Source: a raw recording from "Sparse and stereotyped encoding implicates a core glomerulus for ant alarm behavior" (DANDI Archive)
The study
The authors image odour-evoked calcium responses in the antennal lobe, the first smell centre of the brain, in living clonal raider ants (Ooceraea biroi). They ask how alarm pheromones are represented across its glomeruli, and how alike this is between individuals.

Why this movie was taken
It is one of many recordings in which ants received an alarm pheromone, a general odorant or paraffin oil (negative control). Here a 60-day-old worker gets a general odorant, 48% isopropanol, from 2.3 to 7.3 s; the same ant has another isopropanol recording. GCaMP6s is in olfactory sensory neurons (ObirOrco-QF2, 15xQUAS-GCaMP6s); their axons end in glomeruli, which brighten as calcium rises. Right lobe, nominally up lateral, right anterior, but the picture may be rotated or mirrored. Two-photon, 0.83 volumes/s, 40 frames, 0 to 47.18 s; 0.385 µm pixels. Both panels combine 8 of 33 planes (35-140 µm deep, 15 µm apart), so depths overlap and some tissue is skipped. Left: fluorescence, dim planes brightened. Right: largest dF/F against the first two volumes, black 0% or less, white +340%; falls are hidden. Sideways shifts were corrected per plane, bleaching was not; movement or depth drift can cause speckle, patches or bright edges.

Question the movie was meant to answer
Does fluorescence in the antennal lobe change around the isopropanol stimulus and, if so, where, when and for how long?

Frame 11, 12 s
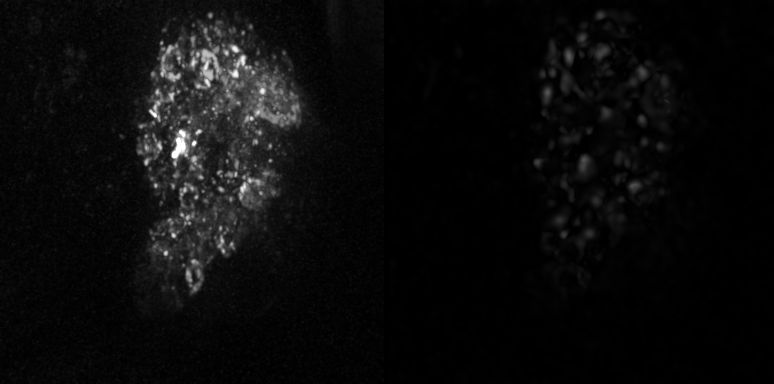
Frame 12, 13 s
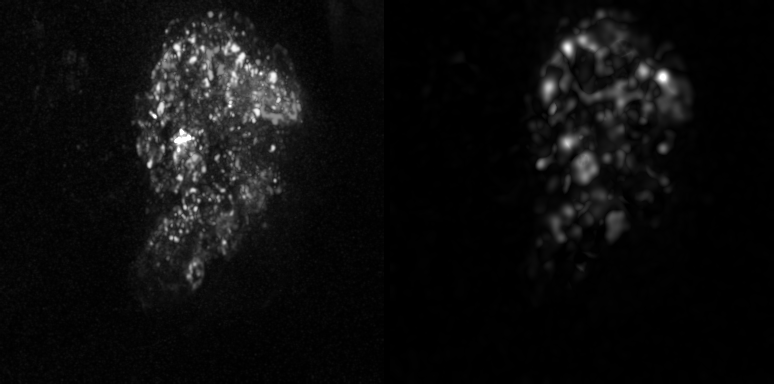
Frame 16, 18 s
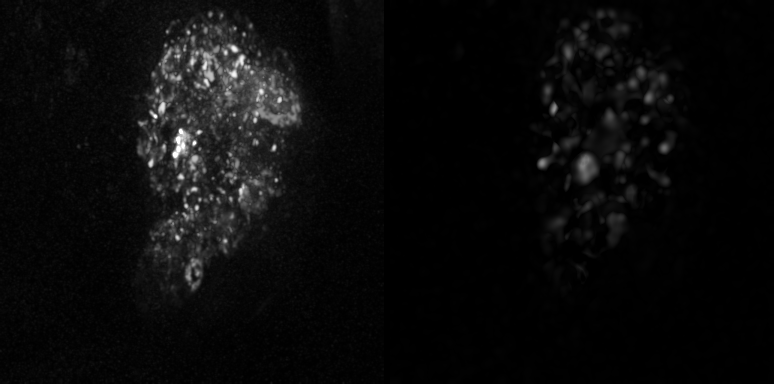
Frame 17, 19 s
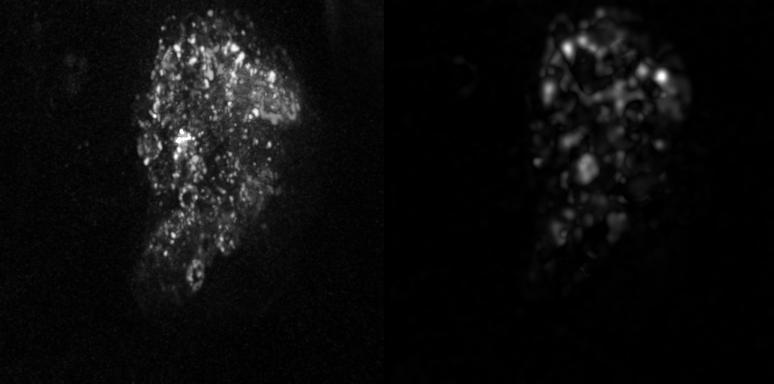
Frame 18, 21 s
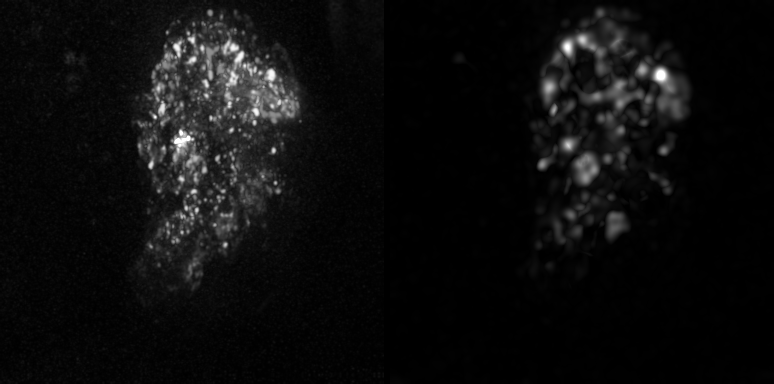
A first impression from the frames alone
Returns toward the resting position recur about every five volumes (6 s), with extra returns about half-way between later on. Seen: full or partial drops in dF/F, most with glomerular rims reappearing, fall at frames 11, 16, 21, 26 (weak), 31, 36 (partial) and 40. That is about every five volumes. Extra returns at frames 28 and 33 make the later series 26, 28, 31, 33, 36, or roughly every 2.5 volumes. The notes describe irregular slipping and do not report this cadence. Inference: a rhythmic body process could be moving the brain, such as gut, pharyngeal or heart pumping. At 0.83 volumes/s, a faster rhythm could be aliased into this slow pattern, so the true rate is unknown. The later extra returns could be a harmonic or a rate change after the odour. The pattern was spotted afterwards and rests on few events, and frames 22-23 and 38-39 do not fit it neatly.

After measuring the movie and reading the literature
Ant brain jumps back repeatedly, but not rhythmically
During one recording the ant's smell centre repeatedly moved away from its starting position and came back, but in 40 images the returns show no steady beat, so there is no evidence yet that a body rhythm drives them.

The first reader saw the antennal lobe repeatedly return to its starting position and suggested a beat of about five volumes (6 s), later doubling, driven by a body pump. The decisive tests, depth tracking per plane, fast imaging and body video, could not be run, and no paraffin-oil trial was supplied.

The returns are real: 6 of the 9 listed events are clear. When displaced, the lobe correlates with the first two volumes at only 0.57-0.67; in frames 11, 16, 21-23, 31, 33 and 40 this recovers to 0.76-0.90 while dF/F collapses and glomerular rims reappear. Both halves of the lobe move together (r=0.97). Sideways shift alone cannot explain it: the best local shift reaches only 0.50-0.55, while an artificially shifted frame is recovered at 0.90. Movement with an out-of-plane part is the simplest reading; its size is unmeasured.

The beat was not detected. Frame 26 is as displaced as its neighbours, 21 is the edge of a return that peaks at 22, and 28 and 36 are slight dips. Clear returns are 5, 6, 9, 2 and 7 volumes apart. Shuffled traces are as regular in 44-71% of trials, and random switching does as well. Autocorrelation at lag 5 is slightly negative, and p is about 0.25 at periods 5 and 2.5.

Limits matter. The comb test found every strict simulated 5-volume beat but only 40% of those jittered by one volume; the interval test is weaker (12-33% except a strict 2.5 beat). So a strict 5-volume beat is excluded and a loose one is not. Frames 11-25 alone are marginally periodic (p 0.04-0.055, uncorrected, two intervals), and frames 11, 16, 21... do form the most returned of five phases, which explains the impression.

Jumps recur in both other movies of this ant (7 and 11 large steps, 13 here), against 1, 0 and 0 in three movies from other subjects, although one of those fell to 0.70 correlation around its odour. None of the five shows a 5-volume period.

Projection shapes what is seen: eight planes are merged, so tissue leaving one plane becomes false dF/F, and 1.2-s sampling could alias a faster pump. Frames 16 and 28 mix both states across the lobe, as a switch within a volume would. Nothing favours a pump over loose mounting or restlessness; the cause is untested.

The nearest paper opened, PMC11265976, excludes trials for motion artefacts. The source paper was not available. What remains is an ordinary motion artefact with an apparent beat from few events.

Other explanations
(1) True slow rhythm of about 5-6 volumes, jittered: about 8%. For: frames 11-25 alone (p 0.04-0.055 uncorrected); low power with jitter. Against: no autocorrelation peak, gap 22-31, absent in 0 of 2 other trials showing jumps.
(2) Fast heart, pharynx or gut pump aliased at 0.83 Hz: about 10%. For: single-volume returns (31, 33) are unresolved; frames 16 and 28 show a spatial mix of states (maps correlate 0.71; 16 against 17 = -0.42), consistent with a switch within a volume, though tilt or calcium could do the same. Against: a steady alias would itself look periodic; long stays displaced (25-30, 34-39). Decisive test, fast single-plane imaging, cannot be run.
(3) Calcium bursts instead of movement: about 1%. Left-panel brightness is only 1-6% lower at returns, while texture swaps throughout the lobe. Calcium changes may still ride on the movement.
(4) Registration or duplicated frames alone: about 1%. No duplicates; sideways shift fails.

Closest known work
Nearest opened: PMC11265976: same species, line and rig; excludes some trials for motion artefacts. Same: movement in max-projection dF/F is a recognised nuisance. Differs: different ants, timing not analysed. What is left as new: only the timing of the jumps in one ant, which shows no beat. PMC12214772, abstract only: brain motion and deformation confound fluorescence; differs: freely moving animal. PMC2944847, abstract only: periodic abdominal contractions move haemolymph in mosquitoes; differs: no brain movement. PMC13733831, opened, abstract only available: rhythmic calcium in developing ant olfactory neurons; differs: neural activity in pupae.

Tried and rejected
Index on raw and locally contrast-normalised images, halves separately, and PC1: same trace, no 5- or 2.5-volume period. Subwindows: only 11-25 marginal, uncorrected. Comb search with positive controls. Markov null. Interval CV on f11-40: p=0.45, but low power. Step thresholds 0.05, 0.08, 0.12: late steps 15/13/10 here, 8/7/2 (799), 11/11/6 (634), against 5/1/0, 1/0/0, 0/0/0; so at 0.05 the gap between 799 (8) and 16004409 (5) is small. Whole-image shift estimates jump by up to 8 px at frames 25 and 27 and were judged unreliable because the texture changes. Template matching of positions across movies was uninformative (correlations 0.5-0.7 across recordings).

